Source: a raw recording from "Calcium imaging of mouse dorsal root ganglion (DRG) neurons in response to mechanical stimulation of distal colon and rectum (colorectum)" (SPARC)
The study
The authors keep the mouse colorectum connected to its DRGs ex vivo, in warm Krebs solution, and record sensory neurons during colorectal distension, mucosal shear and chemical stimuli, to map where responsive neurons lie in thoracolumbar and lumbosacral ganglia.

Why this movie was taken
It is one of many routine recordings, not chosen for what it shows. It shows the L6 DRG of a male mouse (25.8 weeks, saline group). VGLUT2 sensory neurons express GCaMP6f (brighter when calcium rises); widefield. The stimulus, read from the file name, is mucosal shear (fluid flow along the colorectal lining); onset times are not recorded. Only a small share of a ganglion's neurons serve the colon. Top: fluorescence as deposited, reduced in size. Bottom: the same field, aligned, showing each spot's rise over baseline relative to its surroundings (black none, white 7%), lightly smoothed; it hides whole-field changes, and movement, focus shifts or debris can light it up. Rings or crescents there when tissue shifts are probably dust. 175 frames, 0 to 34.8 s, one in 12 of 2100 kept, so brief events may be missed. Scale is not recorded; the record's pixel size and frame rate do not fit this file.

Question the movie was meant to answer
Do any neurons in this ganglion change calcium during mucosal shear, and if so which, where and when?

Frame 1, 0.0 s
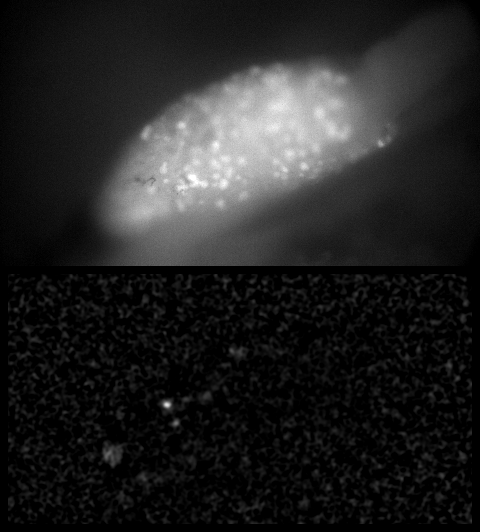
This is an L6 dorsal root ganglion, a capsule packed with sensory cell bodies, continuous with a nerve or root that appears as the dim, tapering cord leaving one end. Each neuron sends one axon branch to the periphery and another to the spinal cord. Spikes set up by endings in the colorectum travel past the soma, and some invade it, opening voltage-gated calcium channels. GCaMP6f in the VGLUT2 neurons reports that calcium entry, with a decay slower than the spikes themselves. Mucosal shear tests whether fluid moving along the lining excites endings that sense light mechanical force; few L6 neurons should qualify, since most serve other targets.

Most of the ganglion is at rest. Many somata glow, but resting brightness mixes indicator level, basal calcium and depth, so the brightest cells need not be active. Against this, one compact, soma-sized spot in the half away from the cord already stands above its baseline, with a weaker one beside it; these are probably one or two neurons with raised calcium. A broader, dimmer patch at the ganglion's far end could be a deep, blurred cell or tissue movement. With shear onset unknown, this early signal could be spontaneous or evoked; its time course should help separate activity from movement.

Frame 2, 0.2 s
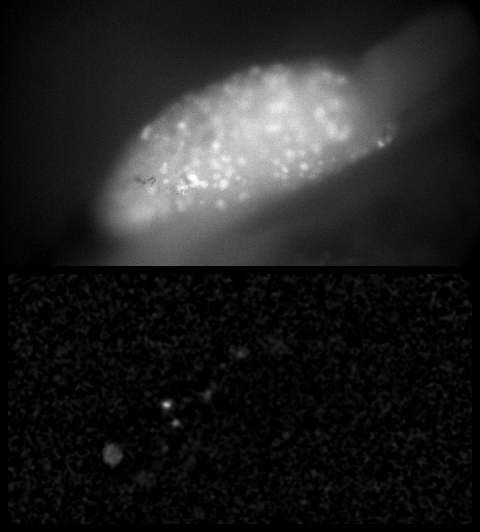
The two compact, soma-sized signals persist with almost unchanged strength, so the raised calcium in these one or two probable neurons outlasts a single frame. That fits GCaMP6f, whose signal usually takes 1 to 2 s to return to baseline in DRG somata after firing (PMC6513768). With no rise seen, it could be the tail of earlier firing, continued firing, or a steady offset from baseline. No new neuron has clearly joined them. The faint patches toward the middle of the ganglion are too weak to count as active cells.

The broad patch at the far end now resolves as an evenly filled disc, several times wider than the compact spots and sitting at the ganglion's margin. A large soma could look like this, but so could an out-of-focus particle or a small shift of the edge, so I would not count it as a neuron yet. A calcium transient should decay over the next second or two, whereas an artefact should hold or follow movement.

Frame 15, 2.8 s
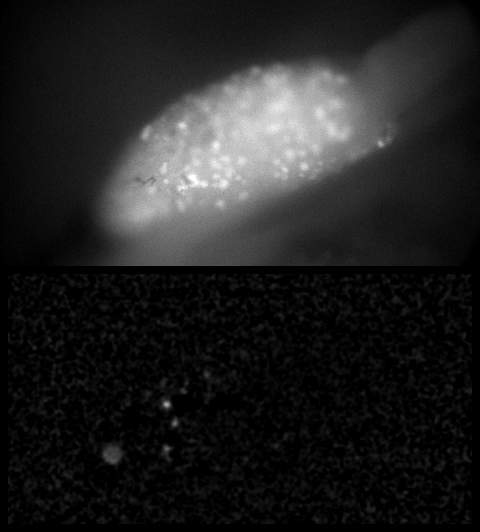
The two compact signals outlast the decay of a single burst: both remain above baseline for 2.6 s, so their neurons are either still firing or sit at a steady offset. Their strengths vary out of step, the weaker one overtaking its neighbour around 1.6 s before falling behind again. That favours two separate cells over one shared shift, though the changes are small.

One mid-ganglion patch I dismissed as too weak deserves more weight: it strengthened at 0.6 s, weakened by 1.0 s and was gone by 1.6 s, a time course that fits a brief calcium transient in one neuron, perhaps slightly out of focus.

The disc at the far end shows no decay, so a single calcium transient is now unlikely and an artefact more so. A small irregular spot has appeared between it and the compact pair since 2.4 s, but nearby patches darken too, suggesting slight tissue movement rather than recruitment. No broader shear response is evident.

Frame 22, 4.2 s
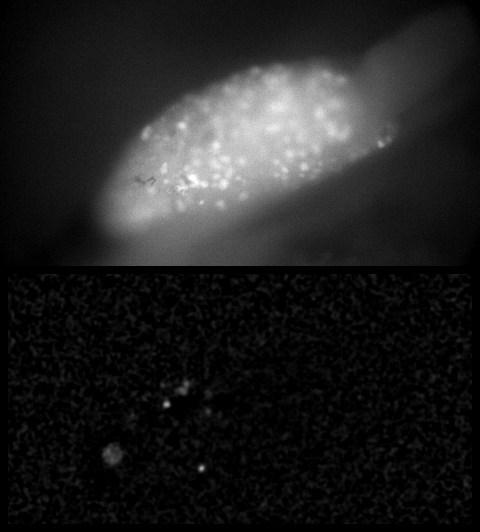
A neuron near the ganglion's lower margin has probably started firing, the clearest recruitment so far. Its soma is first clearly detectable at about 3.6 s and brightens steadily to 4.2 s, by which time its raw fluorescence is about 13% above its level at 2 s. A rise over roughly a second suggests calcium entry summing over several spikes; a focus shift would be unlikely to lift this one cell alone.

The weaker cell of the original pair returns close to baseline while its partner stays raised, with small peaks near 3.0 and 4.0 s, supporting separate activity. Two adjoining patches near that partner strengthened by 3.2 s and persist, but they rose together with the irregular spot, and both sites have darkening on the same side. That pairing fits a small sideways shift of tissue better than neighbouring neurons. A fainter patch toward the upper margin came and went between 3.0 and 3.8 s.

The disc still does not decay. The staggered timing shows no ganglion-wide volley, and without an onset time shear cannot be assigned as the cause.

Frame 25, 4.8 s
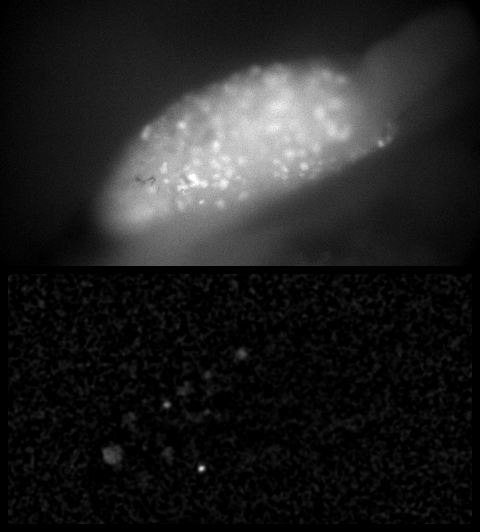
The neuron near the lower margin is still gaining calcium: its soma brightens further to 4.8 s, about 15% above its resting fluorescence, and is now the strongest signal in the ganglion. A rise lasting more than a second outlasts what one spike would produce, so it is probably still firing, with calcium entering faster than it is cleared.

A second cell may have joined it near the upper margin, barely detectable at 4.4 s and clearer by 4.6 and 4.8 s. Its softer, dimmer outline fits a soma below the focal plane, though it is too weak to be sure.

Meanwhile the persistent cell of the original pair dims, which argues against a fixed offset and suggests its firing has slowed. The whole ganglion shifts by about a tenth of a soma's width at 4.4 to 4.6 s. The two patches beside the persistent cell hold until 4.6 s and then largely fade, so this shift explains their loss at least as well as calcium clearance does, and it also weakens the suspected upper-margin cell. Faint irregular patches near the unchanged disc remain uncertain. Activity is thus shifting between scattered cells, not rising together.

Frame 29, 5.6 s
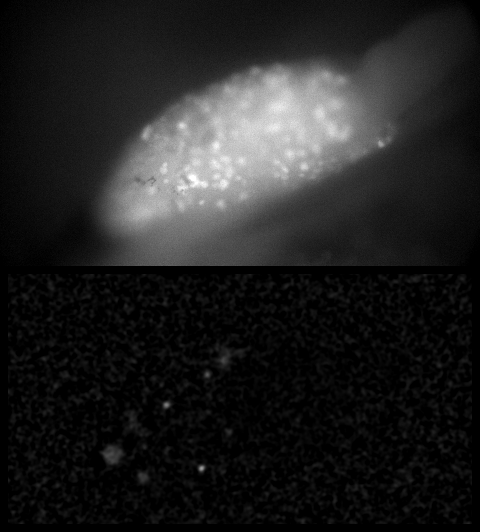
The persistent cell of the original pair has probably fired again. Its signal climbs from 4.8 s to a peak near 5.2 s and falls back by 5.6 s, so the dimming noted earlier was a lull between bursts rather than the end of its activity. A quick rise and slower fall fit a short spike burst followed by calcium clearance and indicator unbinding.

The lower-margin neuron is now past its peak, dimming steadily after 5.0 s in both the raw and baseline-corrected views. Its firing has probably slowed or stopped, though calcium is still raised.

A compact spot between the persistent cell and the upper margin strengthens by 5.0 s and then eases, possibly a third neuron. The suspected upper-margin cell fades as a diffuse patch grows beside it; both are present at 5.2 s, so these may be two deep cells, but tissue movement is just as plausible. A soft patch emerging near the unchanged disc is equally uncertain.

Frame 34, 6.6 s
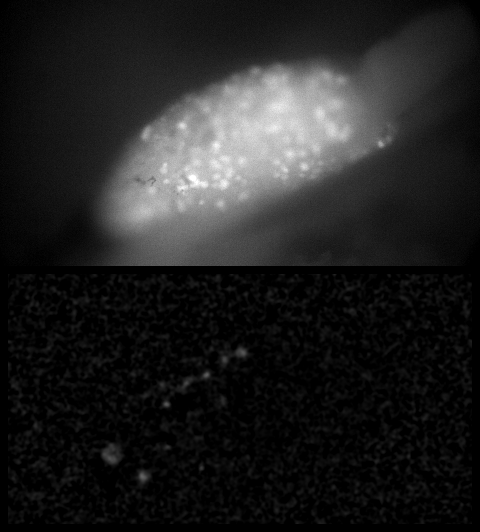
The lower-margin neuron has probably slowed or stopped firing and is clearing its calcium. Its soma dims throughout and is weak in the baseline-corrected view by 6.6 s, but the raw fluorescence is still about 8% above rest, more than half of its peak rise. Clearance is therefore under way rather than finished. This slow rise, peak and fall in one compact cell is the movie's most convincing neuronal transient so far. The persistent cell falls until 6.4 s, then begins to recover at 6.6 s, so it may be firing again.

The suspected upper-margin cells now look less secure. From 6.0 s their patches, together with the possible third neuron, join a beaded line running just inside the margin, with darkening alongside. Several neurons could fire together, but an aligned band with a dark flank more probably marks slight tissue movement. Within it the possible third neuron stays compact and strengthens again to 6.4 s, so a real transient may be superimposed.

The soft patch beside the unchanged disc strengthens and tightens by 6.6 s, so a deep neuron gaining calcium is possible; its later decay should test this.

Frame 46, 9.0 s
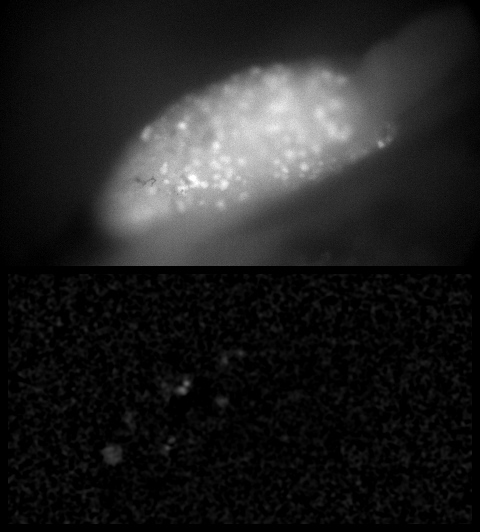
The persistent cell probably fires once more, peaking at about 6.8 to 7.0 s, and then clears its calcium: its signal falls smoothly and is almost gone by 9.0 s. A decline over nearly two seconds fits GCaMP6f recovery in these somata, and its loss ends the activity the cell has shown since the start.

The lower-margin neuron shows a small rebound at 7.6 to 8.0 s on its falling signal. It may mark one or a few spikes, and its calcium still has not returned to rest by 9.0 s. The possible third neuron brightens to about 7.4 s and fades by about 8.4 s, out of step with its neighbours along the beaded line, which favours a separate cell. The soft patch beside the disc is weaker at 7.0 s and gone by 7.4 s while the disc holds, as a deep neuron ending a transient would be.

Around 8.0 s a spot at the line's upper end brightens sharply and decays over a second. The line's two adjoining spots and a small irregular spot beside a dark flank light up with it, so slight tissue movement contributes. A faint compact spot between the disc and the lower-margin neuron appears at 8.8 to 9.0 s. Activity remains sparse, with no clear shear response.

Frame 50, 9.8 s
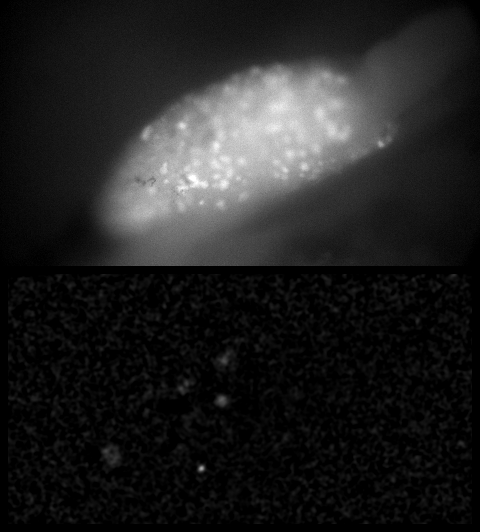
The lower-margin neuron is probably firing again. Its soma is barely detectable at 9.2 s and climbs steadily to 9.8 s, when it is the brightest signal in the ganglion and stands out in the raw fluorescence too. This rise resembles the first, which began near 3.6 s, and fits calcium entry adding up over several spikes. A repeat in one compact cell while most others stay quiet strengthens the case for real activity, but two events cannot separate spontaneous bursting from a shear response.

A second soma-sized spot, inward from the upper-margin line, strengthens more gently from 9.0 to 9.8 s, so another neuron may be gaining calcium. The line's two adjoining spots fade after 9.2 s while its upper end persists as a blurred patch; movement remains the likelier cause there.

The disc is no longer quite constant: it weakens and turns mottled, with a darker centre by 9.8 s, which fits a shifting out-of-focus particle better than a soma.

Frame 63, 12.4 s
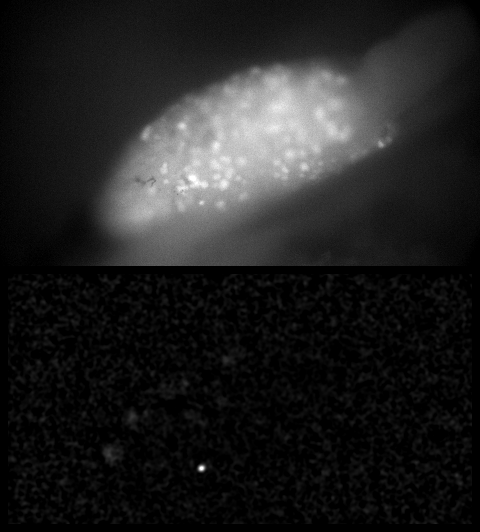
The lower-margin neuron now holds high calcium rather than giving a brief transient. Its soma climbs until about 10.4 s and stays bright through 12.4 s. The raw fluorescence levels off too, at about 18% above its resting level, so the plateau is real and not a display limit. Its first rise was already fading within about a second of its peak, so this longer plateau suggests continued firing, with calcium entry balancing clearance.

The second cell, inward from the upper-margin line, peaks near 10.4 s, dims from about 10.8 s and is weak by 12.4 s. A gentle rise and fall over about three seconds in one rounded soma supports a slightly deep neuron, though it has not cleared completely.

The line's upper end splits into two spots. The outer one rises within half a second to about 10.4 s and then fades over a second or more. That quick rise and slower fall in a compact spot, without a dark partner, fits a brief calcium transient. The line itself returns briefly beside a dark flank, still favouring movement there. A small spot between the disc and the lower-margin neuron reappears near 10.6 s, and a soft patch near the disc remains uncertain. Sustained activity is confined to one cell, with shear unproven as its cause.

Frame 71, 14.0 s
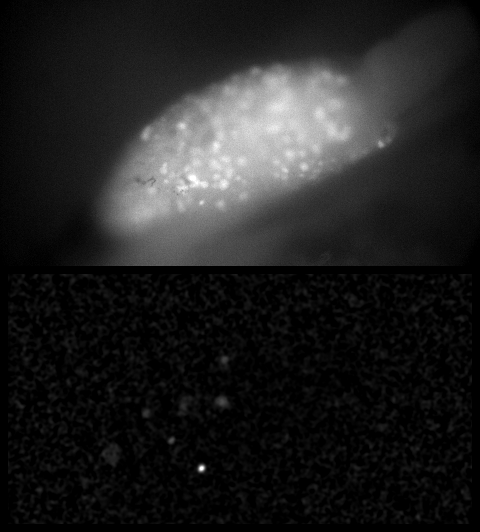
The lower-margin neuron still holds high calcium: its soma stays the strongest signal through 14.0 s, more than three seconds after it levelled off, and its raw fluorescence is equally flat. Without entry, GCaMP6f in DRG somata usually recovers within 1 to 2 s (PMC6513768), so the cell is probably still firing.

The deeper cell inward from the upper margin, which faded by 12.4 s, gains calcium again. Its rounded signal occupies the same place as before and strengthens from 13.2 to 14.0 s, a gradual gain that fits summed spikes in a slightly out-of-focus soma. A compact spot between the disc and the upper margin appears by about 12.8 s, is strongest near 13.4 s and then eases, so a brief transient is probable there.

The small spot between the disc and the lower-margin neuron also brightens near 13.0 s, drops back by 13.6 s and rises again at 14.0 s. Recurrent brief rises in one place suggest a second compact neuron firing intermittently. The disc dims from 13.0 s and partly returns by 14.0 s, so slight movement may still contribute. Sparse activity continues, with no coordinated shear response evident.

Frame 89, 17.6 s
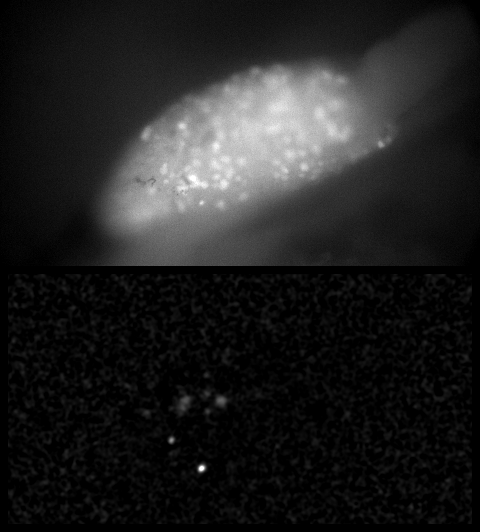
The second compact neuron, between the disc and the lower-margin cell, is firing in growing bursts. Its signal peaks at 14.0 to 14.2 s, is almost gone at 14.8 s, rises again to 15.4 to 15.6 s, dips, then reaches its largest peak near 17.0 s before dropping clearly by 17.6 s. In raw fluorescence these peaks stand about 7, 11 and 14% above rest. Rises that build on incomplete recovery fit spike bursts whose calcium sums, and this confirms the small spot I earlier left uncertain as a neuron.

The lower-margin neuron stays strongly raised throughout, now about seven seconds after levelling off. Its raw fluorescence creeps up to about 22% above rest by 16 s, so it is probably still firing, perhaps slightly faster.

The deeper neuron's signal weakens by 15.2 s, then recovers from 16.4 s. A neighbouring patch recovers with it by 17.6 s, and small spots appear between them, so these may be several cells firing or one slight tissue shift. The disc has meanwhile faded almost completely, with wavering, which suggests drift. Nothing shows a ganglion-wide shear response.

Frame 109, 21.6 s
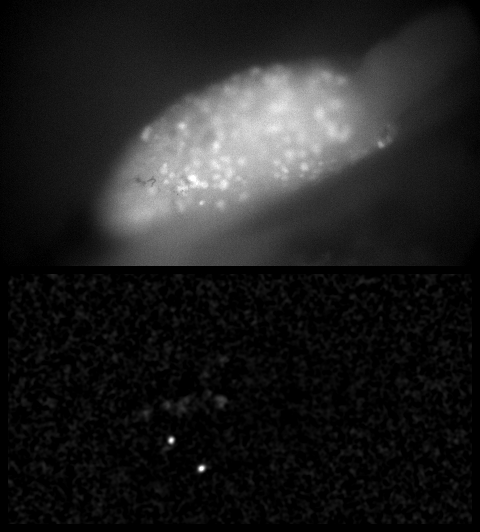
The second compact neuron is bursting repeatedly, while the lower-margin neuron seems to fire continuously. The second cell clears most of its calcium by 19.0 s, when about 3% of raw signal remains. It rebounds at 19.6 to 19.8 s, eases by 20.2 to 20.4 s, then climbs in steps to its highest level in the corrected view at 21.6 s. Rises building on incomplete recovery fit spike bursts with calcium summing between them, and the neighbouring cell does not follow them, which argues against a shared focus shift.

The lower-margin neuron is now about eleven seconds into its plateau, so calcium entry has probably continued throughout. Its raw fluorescence has begun to ease, from about 22% above rest until 20.0 s to nearer 20% at 21.6 s, so its firing may be starting to slow.

The deeper neuron and the neighbouring patch stay raised until about 21.0 s, then weaken together at 21.6 s as faint patches link them into a line toward the disc's former position. That joint change makes slight tissue movement more likely than several cells firing. Shear may have driven the two compact cells, but their timing alone cannot show it.

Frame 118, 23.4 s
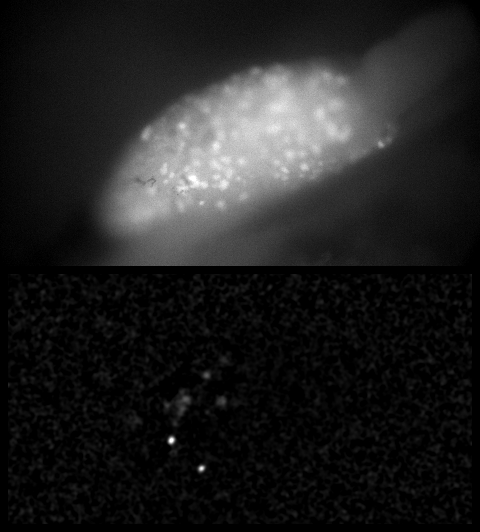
The second compact neuron has moved from separate bursts to sustained high calcium: its soma brightens slightly to about 22.2 s and then stays high through 23.4 s. The raw fluorescence dips only slightly, near 23.0 s, instead of falling by most of its height as after the earlier peaks. Calcium entry now probably keeps pace with clearance, as in the lower-margin neuron's plateau, with closely spaced bursts as the likely source.

The lower-margin neuron is slowing after almost thirteen seconds. The easing that began after 20.0 s continues: its soma is dimmer by 23.2 and 23.4 s, and its raw fluorescence has fallen to about 16% above rest. The opposite drift of these two nearby cells supports independent firing.

Deeper in the ganglion, the linked patches break up and regroup into an irregular cluster, whose shape changes favour tissue movement. The apparent tail below it lies exactly where the weaker cell of the original pair sat, and it strengthens from about 22.6 s, so that neuron may be firing again. The persistent cell's position also brightens briefly near 22.8 s, and two spots toward the upper margin strengthen and fade out of step, as deep neurons could.

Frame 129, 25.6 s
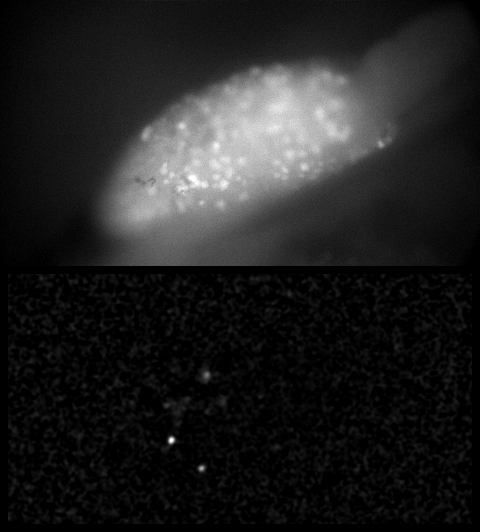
The lower-margin neuron is now clearly slowing: its soma holds briefly until about 24.6 s, then dims stepwise through 25.6 s, continuing the decline noted at 23.4 s. A fall this gradual is slower than free GCaMP6f decay, so the cell probably still fires, but too slowly for calcium entry to match clearance. Adaptation of its ending or a weakening stimulus could each explain this.

The second compact neuron dips at 24.2 to 24.6 s, losing about a third of its raw signal, then regains full strength by about 25.2 s. The dip suggests a brief lull, so its high calcium is probably kept up by closely spaced bursts rather than perfectly steady firing. Its recovery while its neighbour falls again argues against a shared focus change.

The weaker cell of the original pair gives a second, smaller transient, peaking at about 24.4 s and almost gone by 25.6 s. Deeper in, the irregular cluster peaks at 23.8 s and fades by 25.6 s. Toward the upper margin, one spot brightens around 24.2 s as its neighbour vanishes, then the neighbour returns and strengthens by 25.6 s. Both spots are compact and change without a dark partner, so two neurons firing at different times is now more likely than tissue movement.

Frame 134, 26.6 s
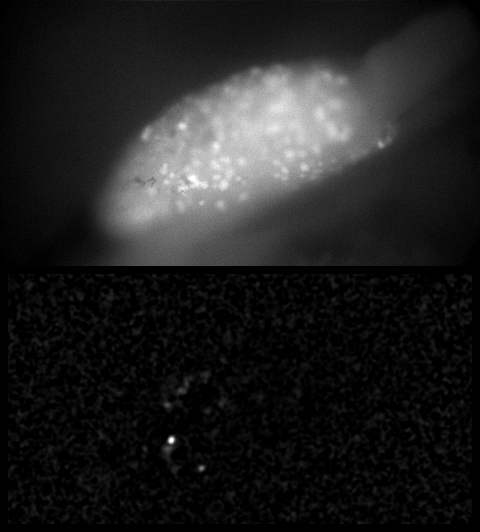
The lower-margin neuron is still slowly losing calcium: its soma dims a little further by 26.2 s, then changes little through 26.6 s, with the raw fluorescence still about 11% above rest, half of its plateau. So much calcium left this long after the decline began points to continued, slower firing rather than a clean stop. The second compact neuron stays strongly raised throughout, in the raw view as well, so calcium entry probably still matches clearance there.

Toward the upper margin, the rounded signal that had returned by 25.6 s fades smoothly to less than half by 26.4 s. That decay over less than a second fits a deep neuron clearing calcium after a short burst, and it began before the tissue moved.

At about 26.4 s the whole ganglion shifts by less than a tenth of a soma's width. A broken arc then emerges beside the rounded signal, crossing near an already bright resting soma, while a curved tail forms below the second compact neuron. Both strengthen together between 26.4 and 26.6 s, with darkening beside the tail, so they mark this tissue shift rather than several neurons being recruited.

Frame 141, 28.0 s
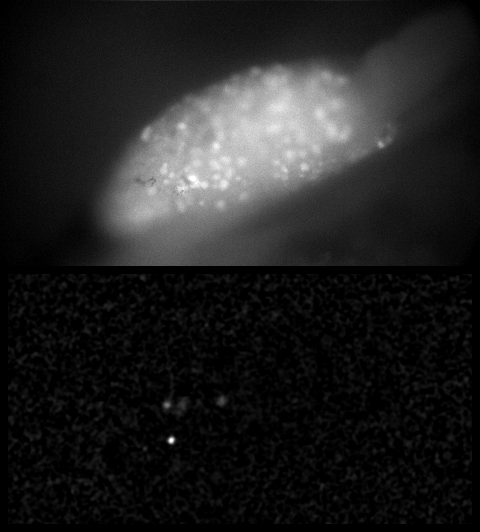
The lower-margin neuron is losing calcium faster and has probably almost stopped firing. Its soma fades in the corrected view and is undetectable there by 27.8 s, but its raw fluorescence is still about 7% above rest at 28.0 s, a third of its plateau. The cell is therefore still clearing calcium, or firing a little, rather than back at rest. The second compact neuron stays strongly raised, so whatever quietened its neighbour did not quieten it; simple loss of a drive common to both is less likely, unless the cells adapt at different rates.

The broken arc fades by 27.0 s and the curved tail shrinks to a patch that fades by 27.8 s, supporting a passing tissue shift. A compact spot that weakens and then strengthens from 27.6 s to a peak at 28.0 s lies exactly where the persistent cell of the original pair sat, so that neuron has probably fired again. The rounded deep cell inward from the upper margin, weak at 26.6 s, also regains signal from 27.0 s. An irregular smear between them keeps some movement possible.

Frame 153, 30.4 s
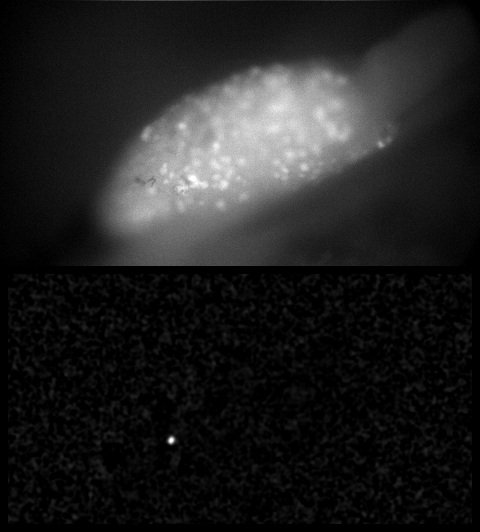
The second compact neuron is the only cell with strongly raised calcium, and it has held that level for about nine seconds, since 21.6 s. GCaMP6f in DRG somata usually recovers within 1 to 2 s (PMC6513768), so the cell is probably still firing. Its raw fluorescence shows small ripples but no decline. The lower-margin neuron is too weak for the corrected view, yet its raw fluorescence is still fading, from about 7% above rest to 4%, with a slight bump near 29.4 s that could be one or a few late spikes.

The other candidates do not develop into sustained responses. The persistent cell of the original pair falls from its peak at 28.0 s and is gone by about 29.4 s, and the deep cell inward from it fades over the same second or so. Two compact spots at the upper margin brighten near 28.4 to 28.6 s and fade by 29.6 s. Decays of about a second without any measurable shift of the ganglion fit brief calcium transients ending at similar times, though a local tissue change cannot be excluded for the irregular smear. By 29.6 s almost all of them are quiet. One cell's persistence does not tie it to shear.

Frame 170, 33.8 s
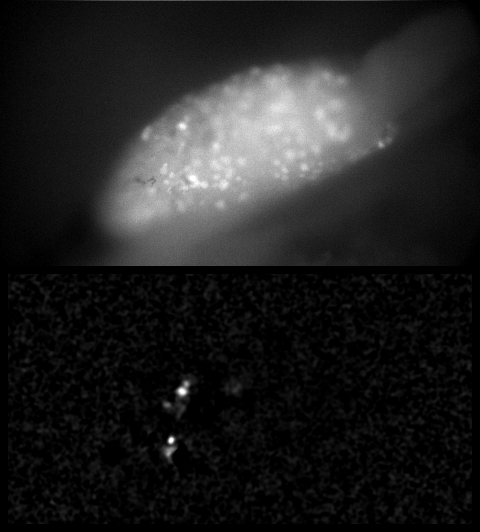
The second compact neuron still holds high calcium, now about twelve seconds after reaching its plateau, and its raw fluorescence is undiminished, so it is probably still firing. The lower-margin neuron's remaining raw signal fades to rest by about 32 to 33 s, roughly twelve seconds after it began to decline, with no renewed firing.

The persistent cell of the original pair gives two small, brief rises, near 30.8 and 32.2 s, each fading within about a second, while a faint patch deeper in wavers from 31.0 to 32.6 s.

Then, at 33.8 s, the tissue in the half away from the cord shifts locally; the rest of the ganglion stays in place. An already bright resting soma toward the upper margin jumps by about 14% in raw fluorescence within one frame, along with a trail of irregular patches. At the same moment a ragged patch below the second compact neuron brightens as tissue beside it darkens. The same pairing was seen near 26.6 s, which favours repeated movement, perhaps transmitted from the attached colorectum. The bright soma's jump is the largest, so it could be firing too; whether its signal outlasts the ragged patch would help decide.

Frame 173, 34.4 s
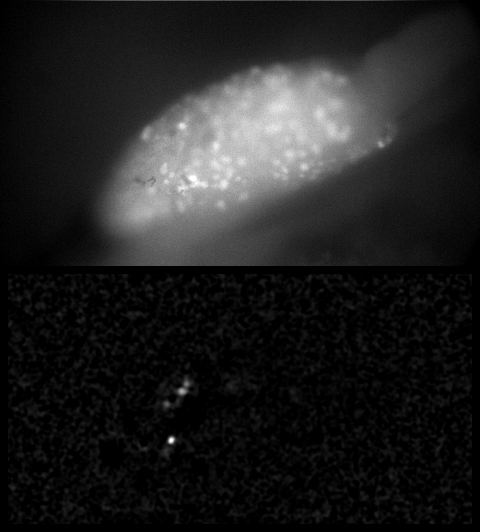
The local tissue shift of 33.8 s has largely reversed. The ragged patch below the second compact neuron and the bright soma toward the upper margin both hold through 34.0 s, then drop together by 34.2 s, which fits movement. The patch returns almost to its starting level, but the soma does not: its raw fluorescence stays about 3% raised at 34.2 s and climbs to about 8% at 34.4 s. Signal that outlasts the displacement makes a real calcium rise in this soma plausible, on top of the movement, although its neighbouring spot also stays raised. The persistent cell of the original pair, next to it, peaks at 34.0 s and is falling gradually, as a brief transient would.

The second compact neuron stays strongly raised through this settling, almost thirteen seconds into its plateau, so calcium entry has probably continued. The lower-margin neuron shows no renewed firing. These two cells remain the best evidence for activity in this ganglion, and their staggered, independent time courses leave a shear response possible but unproven without an onset time.

